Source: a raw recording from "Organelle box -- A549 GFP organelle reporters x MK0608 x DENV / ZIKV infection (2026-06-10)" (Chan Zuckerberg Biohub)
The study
Live A549 human lung adenocarcinoma cells carrying a GFP organelle marker and an mCherry virus reporter are imaged in 3D every 6 h, with or without dengue or Zika virus, and with the replication inhibitor MK-0608 or its solvent DMSO.

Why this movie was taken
It is one field of the uninfected, DMSO (vehicle) control, well 011, one of many fields collected for comparison with infected and drug-treated wells; fields of one well may overlap. Top left: GFP-SEC61B (endoplasmic reticulum), maximum projection that may not span the cells' whole depth. Top right: label-free phase, one plane. Bottom left: mCherry pAL40, a dengue infection sensor; from general knowledge, such sensors are anchored in the ER and move into the nucleus once viral protease cuts them. Bottom right: merge, GFP green, mCherry magenta. Spinning-disk confocal, 0.352 µm per pixel. Only 4 frames, at 0, 6, 12 and 18 h after the first; cells can move, divide or detach unseen between them. No virus was added here. Contrast is fixed, gamma 0.7, and bright parts can saturate; bleaching, drift and focus are uncorrected. Nobody chose this field for what it shows.

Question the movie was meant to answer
Without virus or drug, how do the cells, the ER marker and the sensor look, and does anything change over 18 h?

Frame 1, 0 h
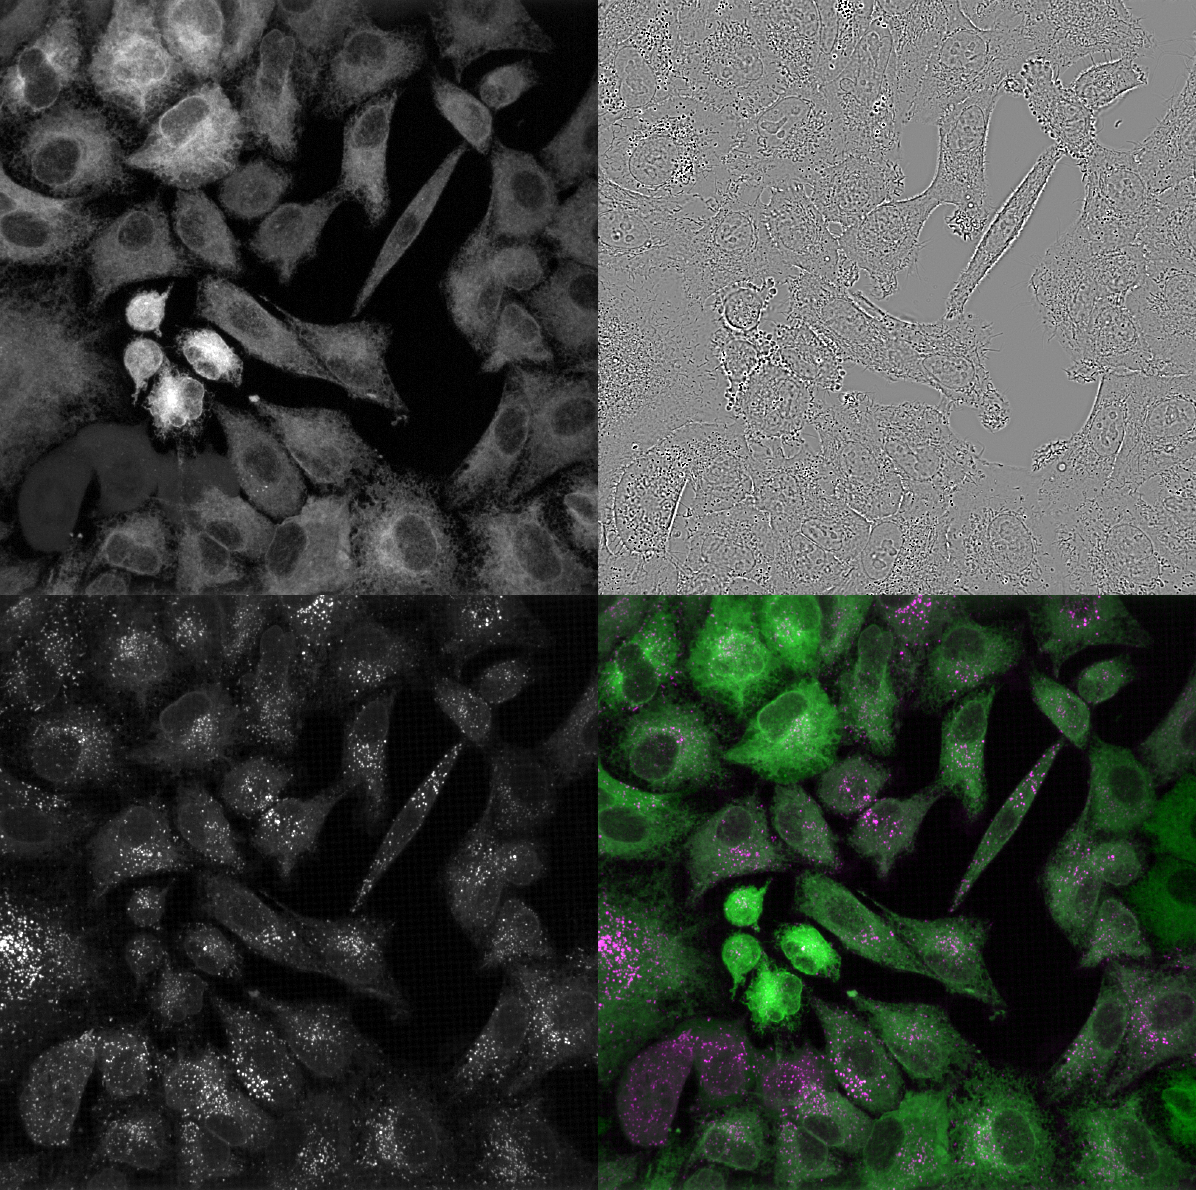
A549 cells, a lung adenocarcinoma line, form a patchy epithelial sheet here, and the field tests how their ER and an infection sensor behave with neither virus nor drug. SEC61B belongs to the channel that passes new proteins into the ER, so GFP-SEC61B traces ER membrane: a dense perinuclear network, thinner reticulum toward the cell edge, and a rim where the ER continues as the nuclear envelope. Dengue and Zika remodel this membrane to replicate. The sensor, probably ER-anchored, should send mCherry into the nucleus only when viral protease cuts it.

At 0 h most cells are spread and attached, bordering open substrate that a spindle-shaped cell partly spans. Marker level varies widely between cells: some glow strongly, while a crescent-shaped cell and its neighbours carry very little GFP, probably reflecting uneven transgene expression. Four small, compact cells have very bright ER; rounding thickens a cell and concentrates its signal, but they could also be stressed or newly divided. Two of them have lobed or multiple nuclear compartments.

Outside its bright puncta, the sensor's weak signal follows the same fine network and nuclear rim as GFP-SEC61B, as an ER-anchored protein should. Most nuclei stay darker than the cytoplasm (about 0.7 of its level), as expected without protease; the rounded, low-GFP crescent cell shows diffuse signal over its nucleus. The puncta, often beside the nucleus, may be lysosomes, where mCherry keeps fluorescing (PMC3931630), or aggregates; no marker here distinguishes them.

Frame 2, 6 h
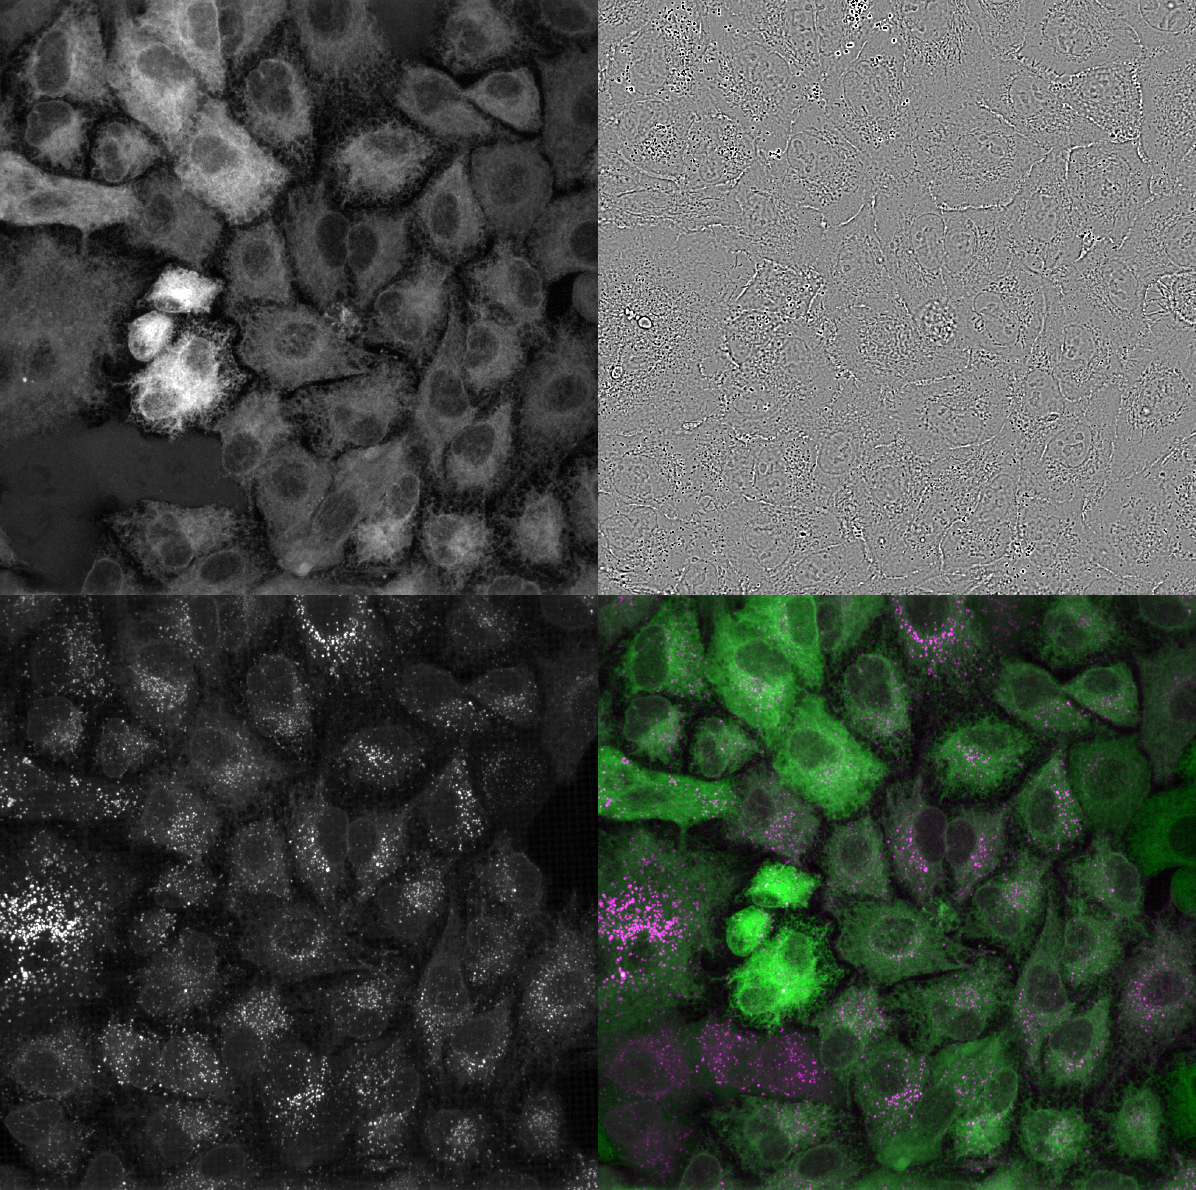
The epithelial sheet has closed its gap: at 0 h cells bordered smooth bare substrate, and by 6 h phase shows cell texture nearly everywhere. Cells probably crawled in and flattened by actin-driven protrusion, helped to some extent by division. Two cells with abutting nuclei in the former gap could be daughters. At one edge of the field a cell has rounded up on retraction fibres, and an overlapping field shows its ER packed around an irregular clear centre with no smooth nuclear outline, so it is probably in mitosis. The spindle-shaped cell is no longer recognizable, probably because it spread among its neighbours. Dark seams in the GFP-SEC61B signal are mostly thin cell margins that little ER enters, since phase shows few bare gaps there.

The compact, bright-ER cluster has also spread, and its largest body now extends lacy reticulum around two nuclei, so it is either binucleate or two overlapping cells. This argues against these cells having been dying. One granular, rounded body in the former gap, with fragmented GFP, may be a cell remnant.

The sensor remains on the ER and in puncta, with nuclei darker than the cytoplasm. The low-GFP cells have flattened, and the one nucleus among them that can be judged is now also the darker compartment, so the haze at 0 h more likely came from a thick, rounded cell than from cleavage.

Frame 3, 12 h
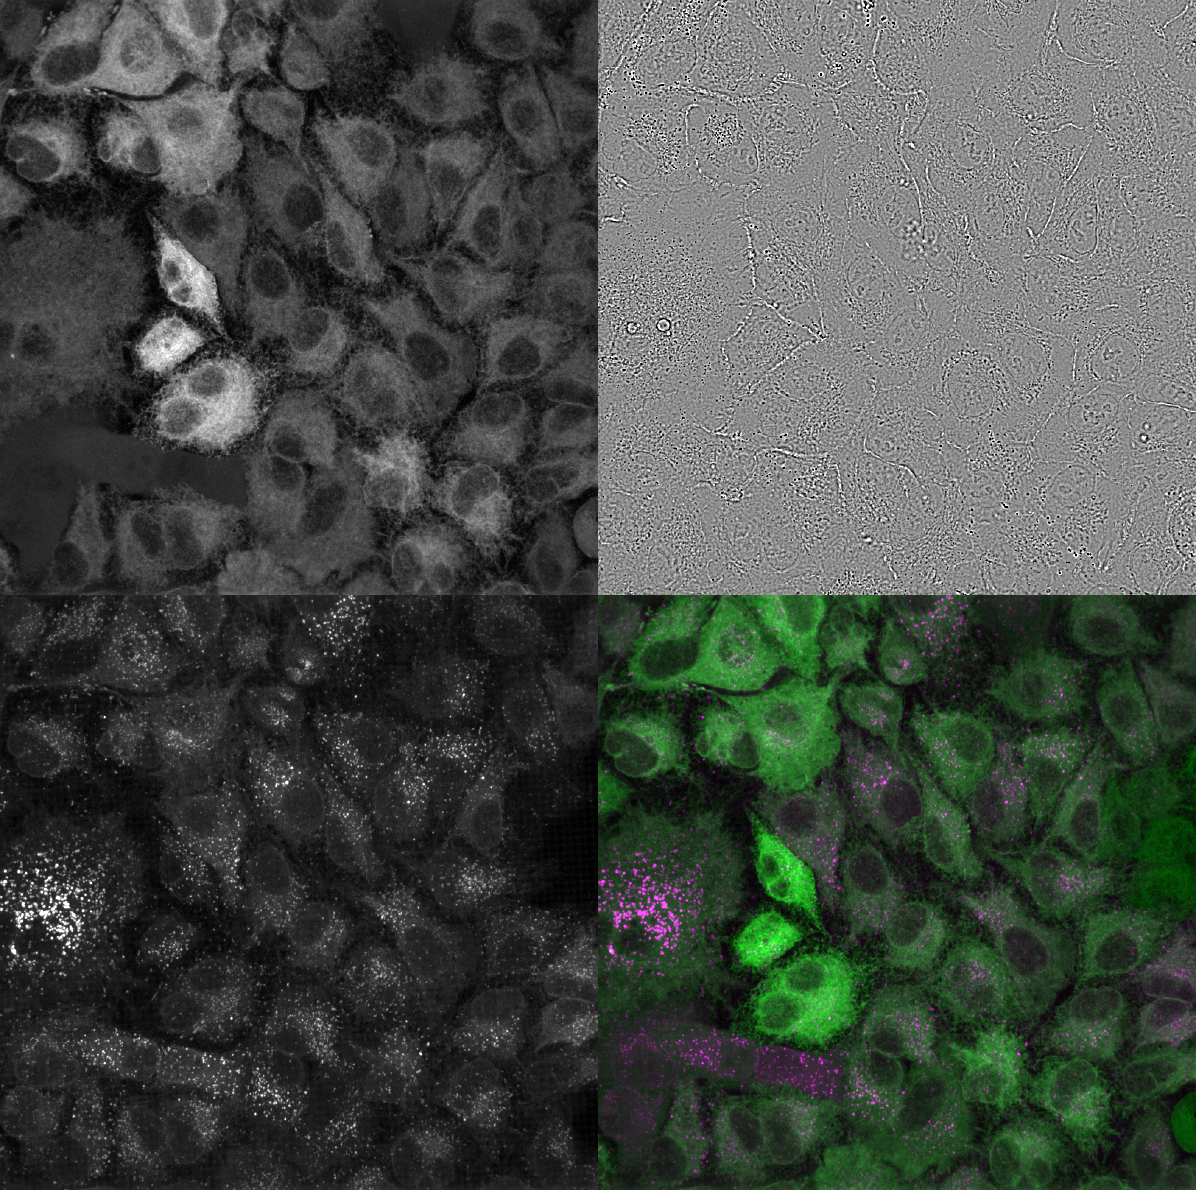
The uninfected sheet stays confluent but keeps remodelling: A549 cells slide past one another and change shape, so many cells beyond the bright cluster can no longer be matched to their 6 h positions. Several are now narrower and elongated, as expected of motile cells under crowding. Division continues too: a rounded cell at the edge of the field, seen whole in an overlapping field, has its ER packed around irregular clear gaps with no nuclear envelope, as in mitosis. The low-GFP strip is several cells in a row, and its inner end has thinned from about 29 to 14 µm as neighbours extended ER-filled cytoplasm toward it.

In the bright cluster, the uppermost cell has stretched into a spindle, with two nuclear compartments in its ER, while the middle one stays compact. The largest keeps two nuclei within one continuous ER, with no border visible between them in phase, which now favours a binucleate cell over two overlapping ones. One nucleus elsewhere is notched, and another lies beside small rounded compartments that could be lobes or micronuclei, both common in tumour lines.

The granular remnant has shifted and loosened, its GFP still fragmented, perhaps carried by neighbouring cells.

The sensor keeps its perinuclear puncta, brightest in the very large, ER-dim cell. No nucleus has newly filled with mCherry, so there is still no sign of cleavage.

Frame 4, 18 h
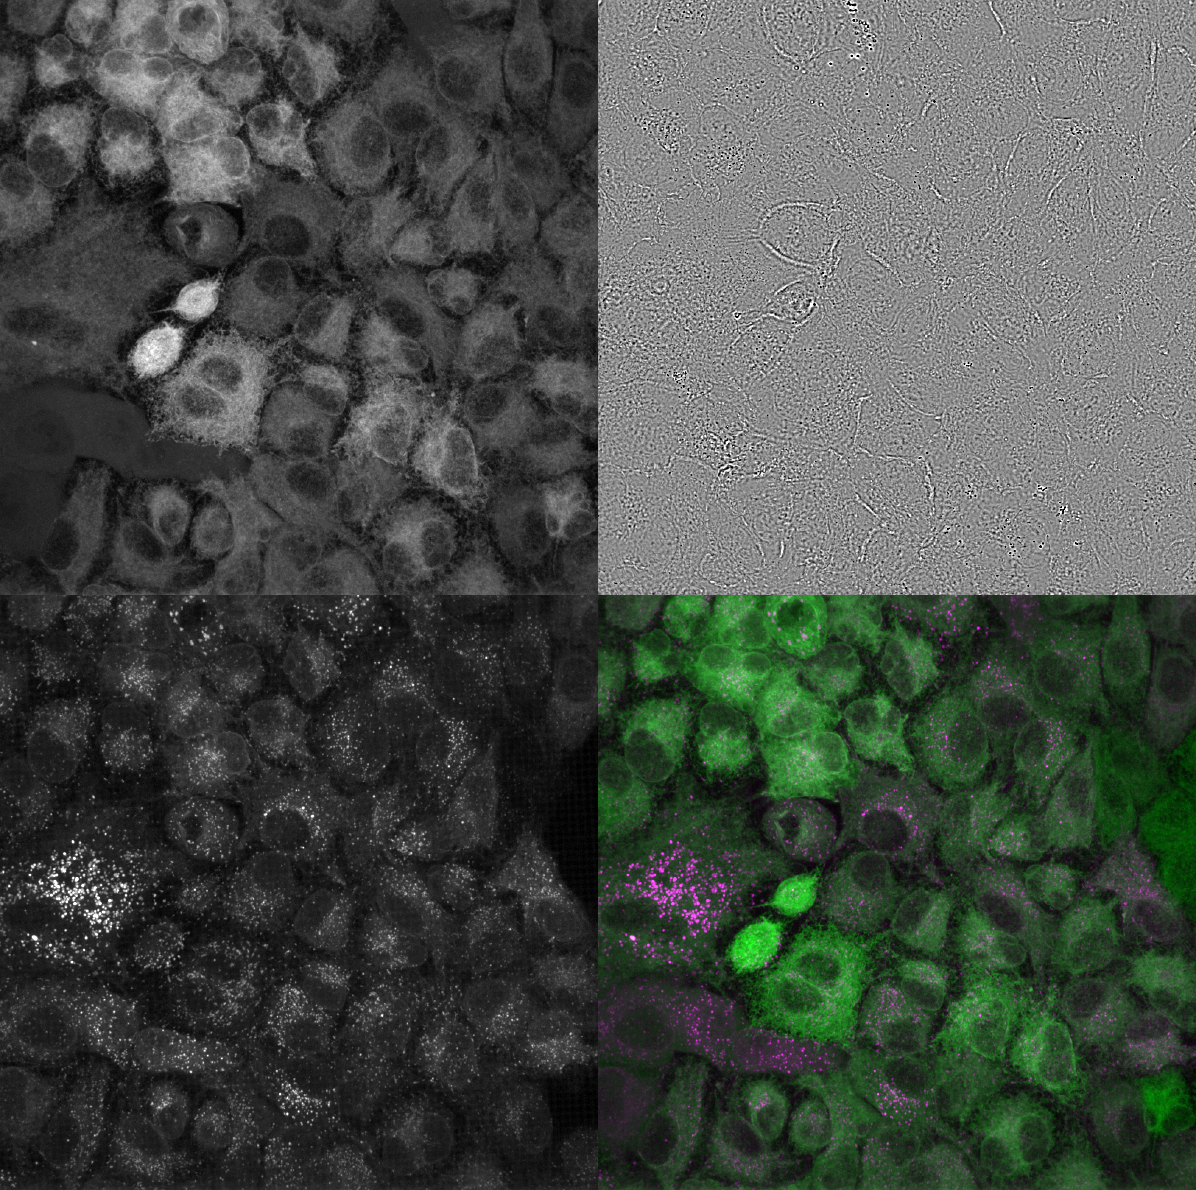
The uninfected cells are packing more tightly, most clearly around the strongly GFP-positive group, where a few broad cells at 12 h have given way to many smaller, rounder ones. Division is at least part of this. Two cells have rounded up with a bright phase rim: one inside that group, one just above the bright cluster. In both, the ER is packed toward the periphery around an irregular clear zone that also excludes the sensor, with wisps of membrane at its border and no smooth nuclear envelope. That is how GFP-SEC61B looks in mitosis in other human cells, where a membrane-free zone surrounds the spindle (PMC9066052), so both are probably in early-to-mid mitosis, although there is no DNA marker. Inward migration may add to the crowding, and lineages cannot be traced across 6 h.

In the bright cluster, the spindle cell has pulled in to a small body with fine processes, probably retracting under crowding, though early stress is possible. Its binucleate neighbour has flattened further, and its ER looks dimmer as it spreads into a broader lacy network. The row of low-GFP cells has spread at its outer end while its inner end keeps tapering, so the cells in it are changing shape separately.

Sensor puncta persist, the brightest somewhat dimmer than before except in the very large cell. No nucleus has newly filled with mCherry: over these four samples, motility, division and crowding give no sign of cleavage.

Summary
Uninfected A549 cells form a motile, dividing epithelial sheet in which the ER is a dense perinuclear network continuous with the nuclear envelope and thinning toward the cell edge. Outside its puncta, the mCherry sensor follows this network and the nuclear rim, supporting an ER anchor; it should reach the nucleus only if viral protease cuts it. At 0 h the sheet bordered bare substrate. By 6 h it had closed the gap, probably by crawling and spreading, with some help from division, and compact cells with very bright ER had begun to flatten. At 12 h cells had slid past one another and elongated, and a broad bright-ER cell enclosed two nuclei. By 18 h the sheet was more crowded, with roughly 75–80 cells against about 50 at 0 h (counted by eye), many of them smaller and rounder in the strongly GFP-positive group. Rounded cells whose ER surrounded an irregular clear centre, probably in mitosis, were present at the field edge at 6 and 12 h and inside the field at 18 h. Throughout, cells in interphase kept a reticular ER, except those with too little GFP to judge, and sensor puncta stayed cytoplasmic, often beside the nucleus.

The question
Largely answered for this field. Without virus or drug, cells stay mostly attached, close gaps, divide and crowd, while the ER stays reticular outside mitosis and varies in brightness mainly between cells. The sensor gives a weak ER pattern plus puncta. Typical nuclei stay at about 0.7 of cytoplasmic sensor level in all four frames; the clearest exception is one rounded low-GFP cell at 0 h, and no nucleus newly fills. In a dengue-infected field of the same dataset, most nuclei are filled with bright mCherry by 12 h, so the sensor can respond. In a similar published ER-anchored sensor, uninfected cells also showed no nuclear rise (PMC9640912). The changes over 18 h are therefore in cell shape, number and density; the brightest puncta also dim outside the very large cell, perhaps from bleaching, focus or dispersal. One field sampled every 6 h cannot give a false-positive rate, and vehicle effects need a DMSO-free control.

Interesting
1. The two reporters vary independently. A row of low-GFP cells carries sensor puncta, while GFP-positive cells at one edge of the field show almost no mCherry. They continue into the overlapping field, beside sensor-bright neighbours, in every frame, so dim illumination is not the cause; silencing or unequal integration in a small clone is likely (moderately sure). At 6 and 12 h a cell without sensor appears to be dividing there, so the gap may grow. Such cells could be scored falsely as uninfected. Sorting, and mCherry immunostaining or DNA copy number, would test this.

2. Four compact bright cells at 0 h become three bodies by 6 h, the largest with two nuclei that persist to 18 h. Two of the four already had lobed or multiple nuclear compartments at 0 h, and a neighbouring bright cell shows two at 12 h, so abnormal nuclei may run in this group. Fusion, failed cytokinesis or an already binucleate cell could explain the pair (low confidence on mechanism). Imaging every 5–10 min with a membrane and DNA marker would separate them.

3. A very large, ER-dim cell holds the brightest sensor puncta at every time, and at 18 h shows two ER-poor areas that may be nuclei. It could be polyploid or senescent, with lysosomes storing mCherry (speculative). DNA content, senescence-associated β-galactosidase and LAMP1 staining would test this.

